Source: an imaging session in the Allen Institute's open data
# In a running mouse, half of visual cortex's inhibitory cells grow more active the longer a picture stays still

A picture that does not move might be expected to leave visual cortex quieter and quieter. In this mouse, half of the inhibitory neurons did the reverse. While the animal ran in front of a motionless grating, they grew steadily more active for 15 seconds or longer. Each new grating knocked them down, and the climb began again. A smaller group, about one cell in eight, jumped at each change and then faded. Activity passed back and forth between the two groups in a sawtooth that continued after the mouse had stopped working for water.

The same population also separated two horizontal gratings as well as it separated horizontal from vertical. Its code for two vertical gratings shifted during the hour.

## The circuit and the experiment

Cortical inhibitory neurons fall into a few families. Parvalbumin (PV) cells inhibit the cell bodies of excitatory neurons, and somatostatin (SST) cells inhibit their dendrites. Cells containing vasoactive intestinal peptide (VIP) mainly inhibit SST cells, which inhibit them in return. Layer 1 has its own slow-acting inhibitory cells. Here all families could carry the calcium indicator jGCaMP8s, so they were seen together, but none can be identified by name.

The recording covers 475 cell bodies in primary visual cortex, in eight planes from 32 to 322 µm deep, each sampled about 11 times a second for an hour. Activity is given as percent fluorescence above baseline (ΔF/F), and differences in percentage points.

The mouse, a four-month-old male, was at the first training stage of a change-detection task. In this protocol a static grating fills the screen and switches orientation with no blank in between. A lick within a second earns water, and premature licks postpone the switch. There were 312 changes, and each grating stayed for 7 to 51 s (median 9 s). Vertical gratings (0° or 180°) alternated with horizontal ones (90° or 270°). The images were not stored, so these descriptions rest on the protocol and the usual angle convention.

The mouse ran for 71% of the hour but worked only from about minute 12 to minute 26. In that spell it answered 42 of 51 changes (82%), where its spontaneous licking would have scored about 28%. Afterwards it was credited with 19 of 195, mostly for contacts within 0.3 s that may have been accidental. It licked repeatedly for only 4 of the 32 drops then delivered, free ones included.

## 1. A change brings a brief burst and a long dip

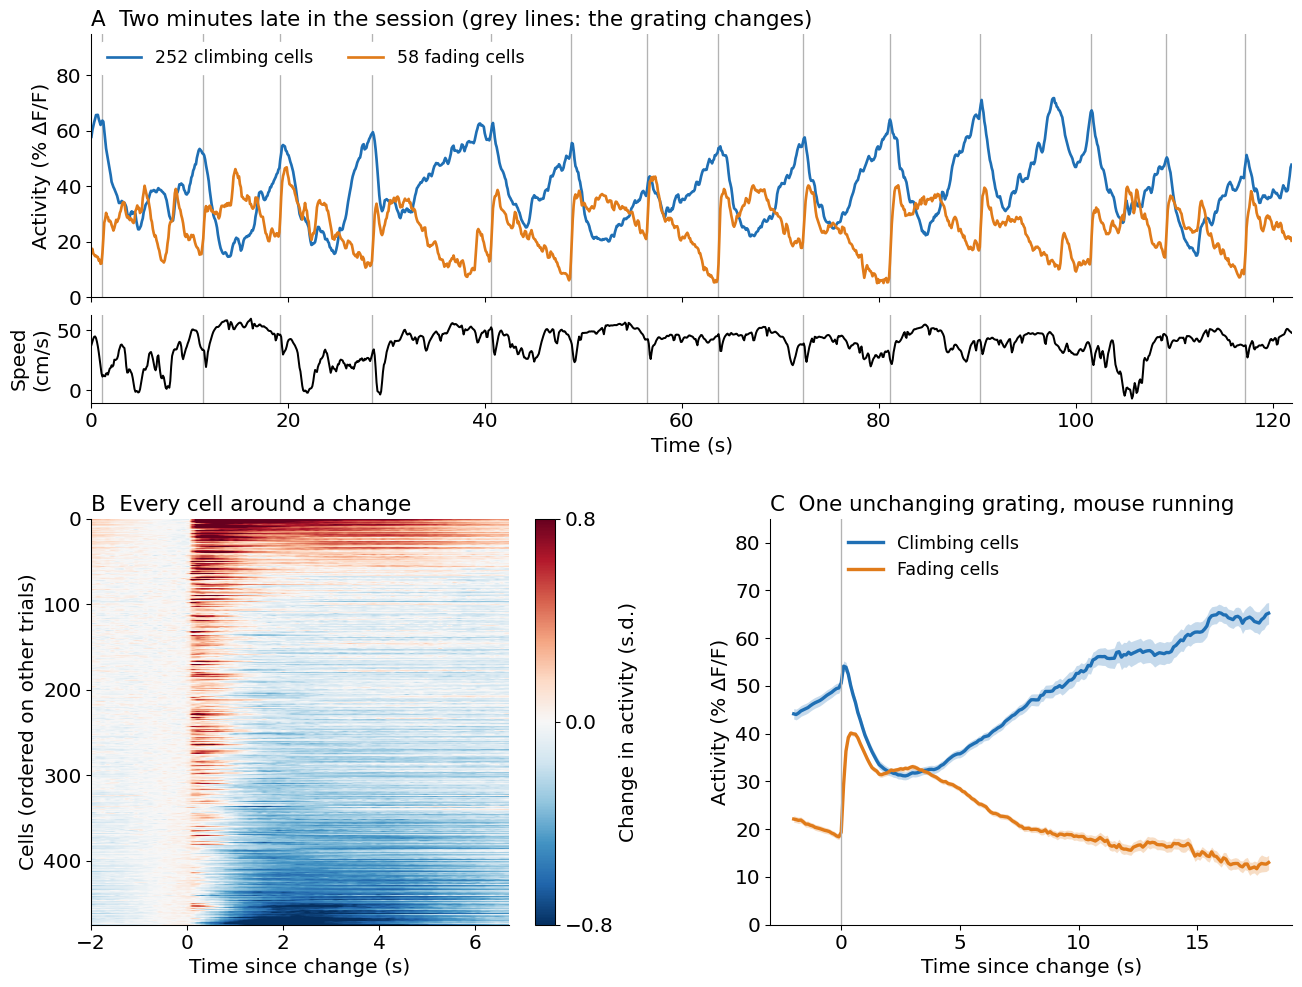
The cells responded within one imaging frame of each change. In the first half second, 339 cells (71%) were excited and 54 (11%) were suppressed. Then the balance reversed (panel B). Between 1.5 and 4 s, 330 cells (69%) were below their level before the change, by a median of 8 points, and only 71 (15%) were above it. The commonest pattern, in 204 cells, was a burst followed by a dip.

The mouse tended to slow at a change, and slowing lowers these cells' activity, but that does not explain the dip. On 90 changes with no licking or water, after which the mouse was promptly back at speed, the population fell by 7.9 points. Across all changes it fell by 6.9. All 330 cells also dipped before the glow of the surrounding nerve fibres, the neuropil, was subtracted. Sham changes, when the grating stayed the same, produced no dip.

The burst is probably feedforward excitation from the thalamus and nearby excitatory cells. The dip could be inhibition by the minority that stays active, or a loss of excitation as the whole local network is damped. Calcium signals cannot separate the two.

## 2. Half the cells then climb while a minority fades

With running, licking, reward and slow drift taken into account, 252 cells (53%) were more active 14 s after a change than at 3 s. These climbing cells are largely the ones that had dipped. Another 58 (12%), the fading cells, declined over the same period, and all but one of them had burst at the change. The two groups are the opposite sides of a continuum, not separate clusters.

During running, the climbing cells doubled their signal, from 32% at 2–4 s to 64% at 14–20 s (panel C). The fading cells fell from 33% to 14%. Because climbers were more numerous, the mean of all cells rose from 30% to 48%, while running speed fell slightly, from 33 to 28 cm/s.

The climb is visible on single trials (panel A). Of 24 gratings that lasted over 15 s with the mouse running, 22 showed a rise in the population. So did 24 of 27 through which it ran for over 10 s without a single lick. The climb occurred under all four gratings, and each cell's tendency to climb or fade held from one half of the session to the other (correlation 0.78). The population therefore carries the age of the picture. On held-out stretches of running, it gave the time since the last change with a median error of 1.3 s, against 2.4 s for a constant guess.

Other work offers two explanations. In trained mice, VIP cells ramp up between familiar flashed images and ramp further when an expected image is omitted (Garrett et al., 2020, eLife), which could reflect expectation. But ten seconds of a high-contrast drifting grating also makes VIP and PV cells gradually more active while most SST cells decline (Heintz et al., 2022, Nature Communications), which is a form of adaptation.

This session leans towards adaptation. The climb continued well past the typical time of the next change. It was about twice as large in the second half hour, when the mouse largely ignored the water, though it also ran more. One unplanned event points the same way. The task ended 4.5 s after the last change, presumably leaving a blank screen, and within a second the climbing cells leapt from 33% to 69%. It was as though the grating had been holding them down.

A reasonable guess is that a fresh grating drives SST-like fading cells, which suppress the climbers and release them as their own drive wanes. The evidence for a direct link is inconclusive. The two groups' moment-to-moment fluctuations were opposed, but only after neuropil subtraction. An expectation of visual change, unrelated to water, also remains possible.

## 3. Two planes 50 µm apart behave very differently

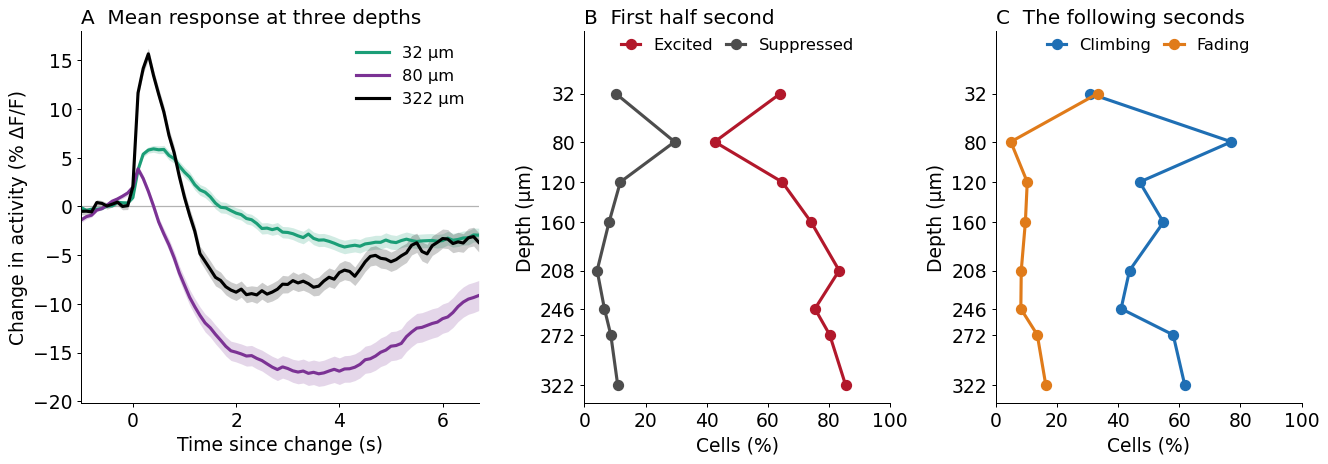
The sawtooth was strongest at 80 µm, near the border of layers 1 and 2. There, 47 of 61 cells (77%) climbed and only 3 faded. The median dip there was 15 points, against less than 6 in every other plane. These cells often skipped the burst: 30% were suppressed in the first half second, compared with 9% of cells elsewhere.

At 32 µm, within layer 1, fading cells were as common as climbing ones (13 and 12 of 39). They made up a third of that plane and a tenth of the deeper population. The mean layer 1 response was small and prolonged, lasting more than a second after the change.

Below 80 µm the burst grew with depth. Its median size was 0.7 points at 80 µm, 5 points at 208 µm and 12 points at 322 µm, where 85% of cells were excited.

Known anatomy suggests a reason. VIP cells are concentrated in upper layer 2/3, and they are suppressed by high-contrast drifting gratings (Millman et al., 2020, eLife). PV cells and thalamic input become denser towards layer 4. The 80 µm plane may thus be rich in VIP cells and the deep planes in PV cells. Climbing is unlikely to be simply a VIP signature, however, because 62% of the deepest cells climbed too. Each depth was sampled by just one field of view.

## 4. Cells distinguish two gratings of the same orientation

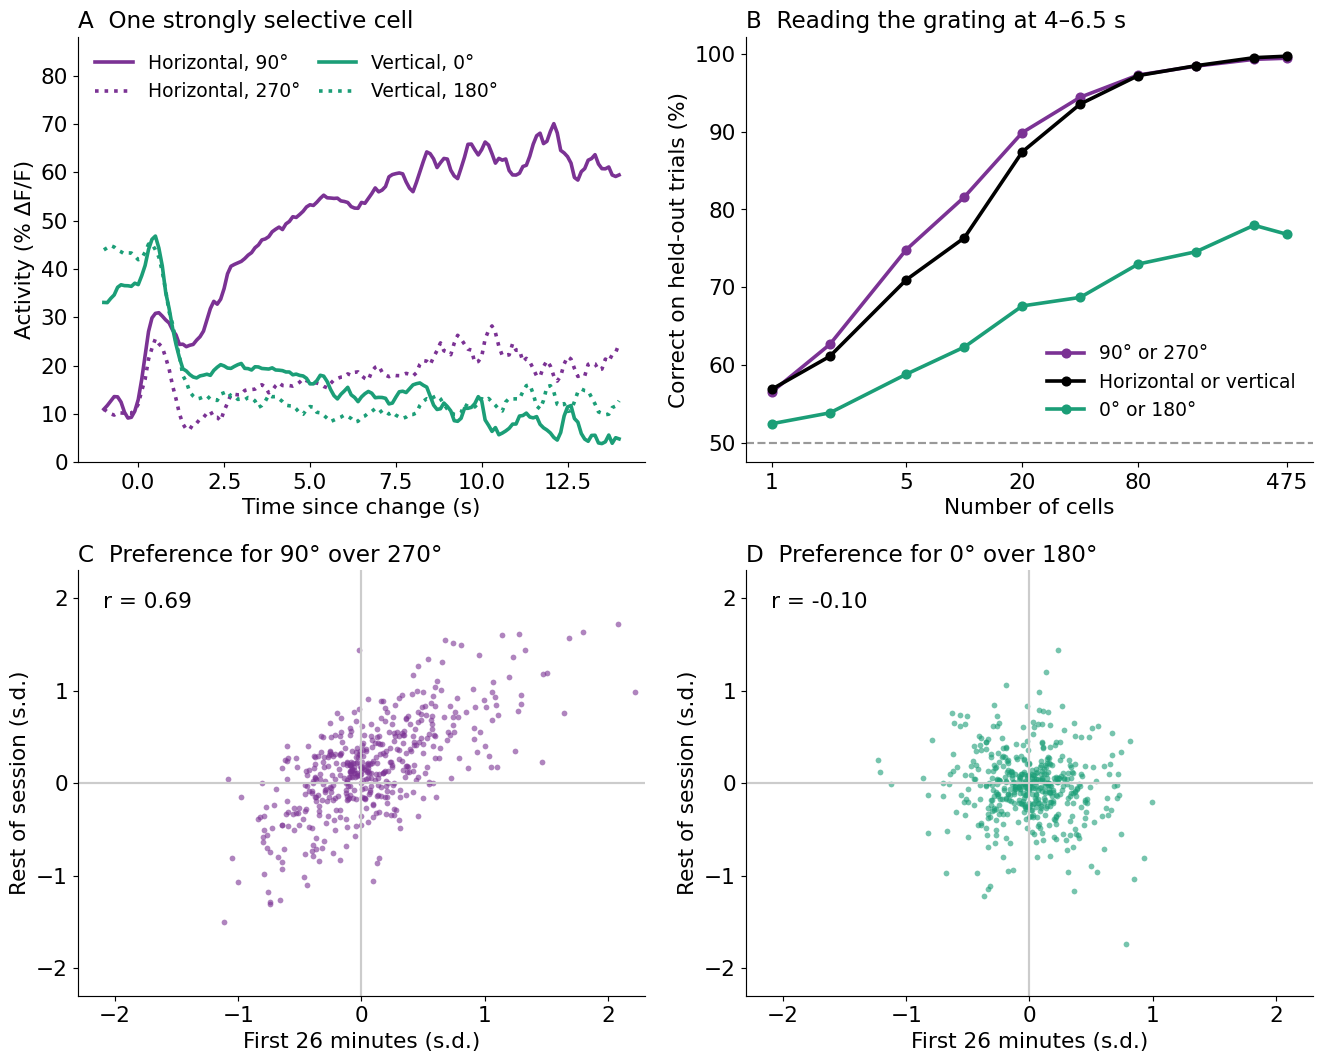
Turning a static grating through 180° leaves its orientation unchanged. It can only alter where the light and dark bars fall. Yet 4 to 6.5 s after a change, 312 cells (66%) distinguished 90° from 270°, about as many as distinguished horizontal from vertical (305). Shuffled labels yielded about one such cell. The median cell differed by 8 points between the two horizontal gratings and by 6 between orientations. Some cells climbed far higher under one of the four pictures than under the rest (panel A).

Few cells were needed to read this out (panel B). On held-out trials, five randomly chosen cells told 90° from 270° with 75% accuracy, 20 cells with 90% and the whole population with 99%. Orientation gave 71%, 87% and over 99%. Running and licking alone could not identify the horizontal grating.

The signal did not wear off. A readout trained on shorter presentations identified all 27 long-lasting horizontal gratings at 12–15 s. This limits the adaptation account above: whatever weakens during the climb, information about the picture does not.

Preferences were lopsided, with 222 cells favouring 90° and 90 favouring 270°, and the neuropil carried the distinction as well. They were also intermingled. Cells within 40 µm of each other across the cortical surface agreed no more often than distant ones (58% and 57%).

Inhibitory cells are usually described as pooling many neighbours and so being broadly tuned. Here pooling apparently did not erase bar position. The probable reason is that this 400 µm patch views a small part of the screen, so shifting the light and dark bars alters much of its input at once. Each cell's own mixture of light-driven and dark-driven inputs would then set its preference.

## 5. The code for vertical bars shifts while the horizontal one holds

Taken over the whole hour, the two vertical gratings were much harder to separate. Only 129 cells (27%) distinguished them, and the whole population reached 77% accuracy. Yet on running trials after minute 26 it reached 92%.

The vertical signal was present but changed with time. During running, the cells' preferences for 0° or 180° repeated moderately within the first 26 minutes (correlation about 0.45, from only 28 presentations) and well within the remainder (0.77). Between those periods they were unrelated (−0.10, panel D). In the first 12 minutes they were even partly the reverse of the late pattern (−0.48). Preferences for 90° or 270° survived from the first period to the second (0.69, panel C), as did orientation preferences (0.83).

Drift of the microscope or loss of cells should have scrambled all three preferences. A likelier cause is the eye. Head-fixed mice move their eyes mainly horizontally (Meyer et al., 2020, Current Biology). A sideways shift of gaze slides vertical bars across a cell's receptive field but leaves horizontal bars almost where they were. If gaze settled in a different place as the hour went on, an unchanged circuit would appear to rewrite half its code. No eye measurements were available, so this is a prediction.

## 6. Running lifts most cells, the climbers above all

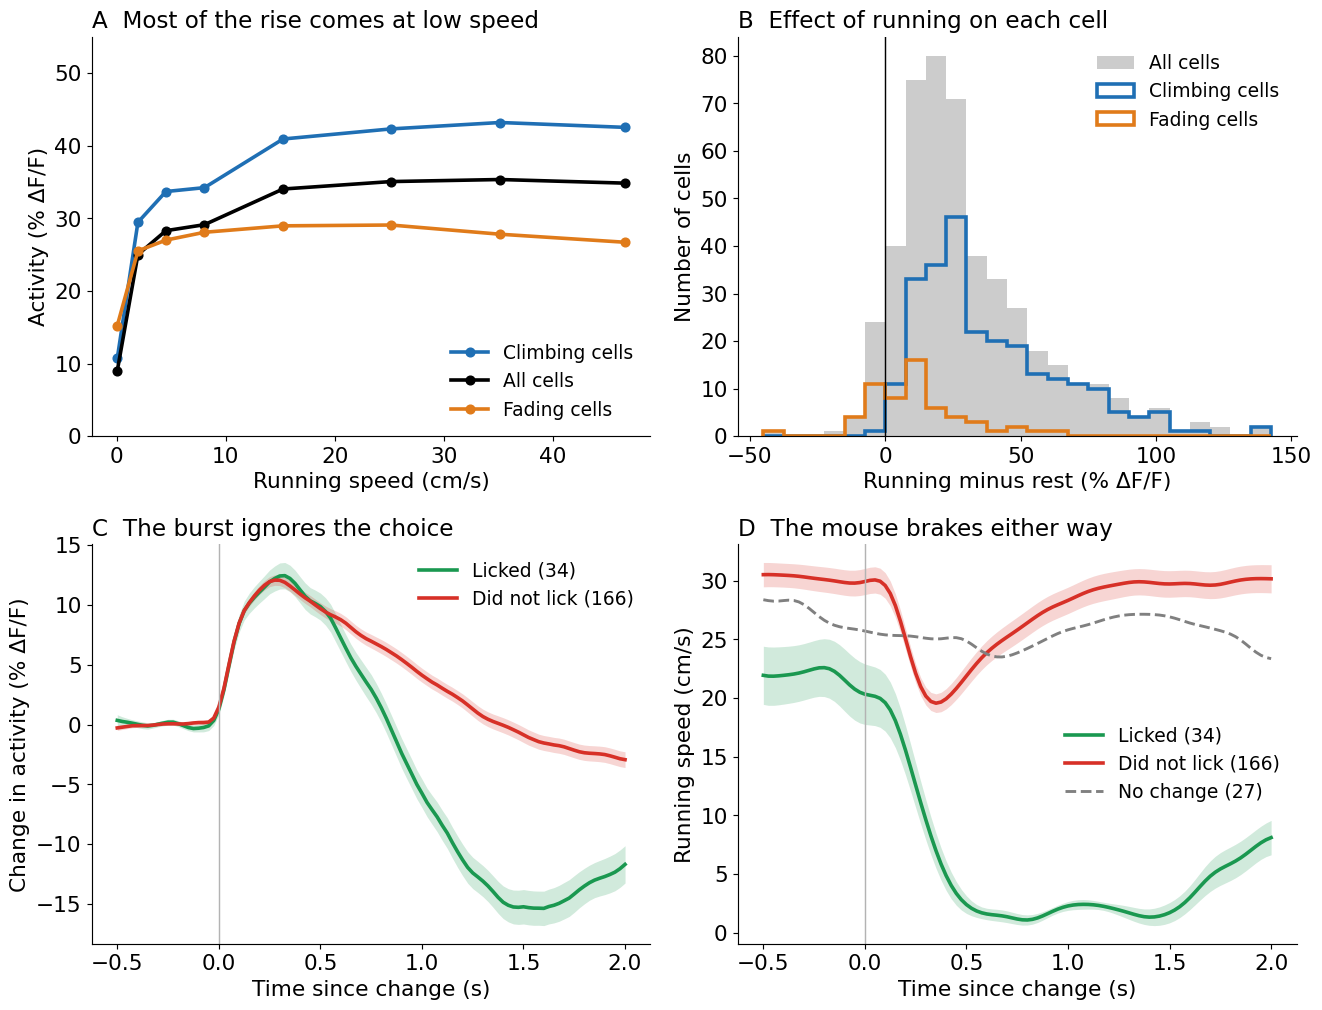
Running was the largest influence measured. It alone accounted for 20% of the median cell's variance on held-out data, against 9% for the gratings and their timing, and nothing detectable for licks and rewards. Mean activity was 7% at rest and 37% during running. In all, 406 cells (85%) rose. Five random cells told running from rest with 83% accuracy, and 20 cells with 90%.

At most eleven cells clearly fell with running, and no more than three did so before neuropil subtraction. True suppression by running was therefore rare. In the raw signal, 98% of cell bodies brightened, typically about twice as much as their surroundings. Movement of the brain through the focal plane would be expected to dim many of them.

The population behaved nearly like a switch (panel A). After minute 26 its activity was 9% when the wheel was still, 25% at just 1–3 cm/s, and level at 35% above 20 cm/s. That plateau hid opposing cells. Above 10 cm/s, with drift and the age of the picture allowed for, 44 cells consistently rose with speed and 31 consistently fell. Over the hour, the population still predicted 72% of the variance in running speed.

Running raised 97% of the climbing cells, by a median of 30 points across the group, but only 53% of the fading cells, with a median of 10 (panel B). The sawtooth was clear only with this lift. On 22 changes when the mouse stayed still, the dip was only 1.4 points, within the noise, perhaps because little activity was left to remove. Nor did the climbers measurably climb in a resting mouse. The burst survived at about two-thirds of its running size.

Locomotion is known to activate VIP, SST and PV cells alike during visual stimulation (Pakan et al., 2016, eLife). That fits the broad rise here, although it leaves the weak lift of the supposedly SST-like fading cells unexplained. The step at low speed suggests an arousal signal, such as acetylcholine, that accompanies movement. Working for water gave no clear extra lift: at matched speed and picture age, raw fluorescence in the working spell was within 1% of its later level.

## 7. The cortex and the legs register changes that the tongue ignores

The burst did not predict whether the mouse would lick (panel C). During running, the excited cells rose by 9.8 points in the first 0.3 s on 34 answered changes (leaving out the suspiciously quick contacts), and by 9.8 points on 166 ignored ones. Nearly all the answers came before minute 26 and most of the ignored changes after it, so a modest difference could be hidden. The population detected 98% of answered changes and 97% of missed ones, with 4% false alarms. The traces parted only after half a second, when the licking mouse had stopped to drink.

The animal itself reacted to the changes it ignored (panel D). It braked by a median of 30%, against 6% at sham changes. It was slowest at 0.35 s and nearly back to speed by 1 s. Most misses in this session were therefore probably failures of motivation, or of a still weak link between change and water, and not failures to see.

The inhibitory burst did not predict the strength of the brake. Their sizes were unrelated from trial to trial (correlation 0.06). Over the last 35 minutes the brake shrank from 45% to 18% while the burst stayed near 10 points. The brake may be an orienting reflex, or a remnant of stopping to drink, that wanes in circuits beyond these cells.

## What this adds

In this one mouse, the level of inhibitory activity depended on whether the animal was moving and on how long ago the picture had changed. The pattern across cells said which picture it was, apparently down to the position of the bars. If the fading and climbing cells prove to be different families, then a new scene and a ten-second-old scene would meet different kinds of inhibition, aimed at different targets. Identifying these cells molecularly and tracking the eye would test the two main guesses made here.

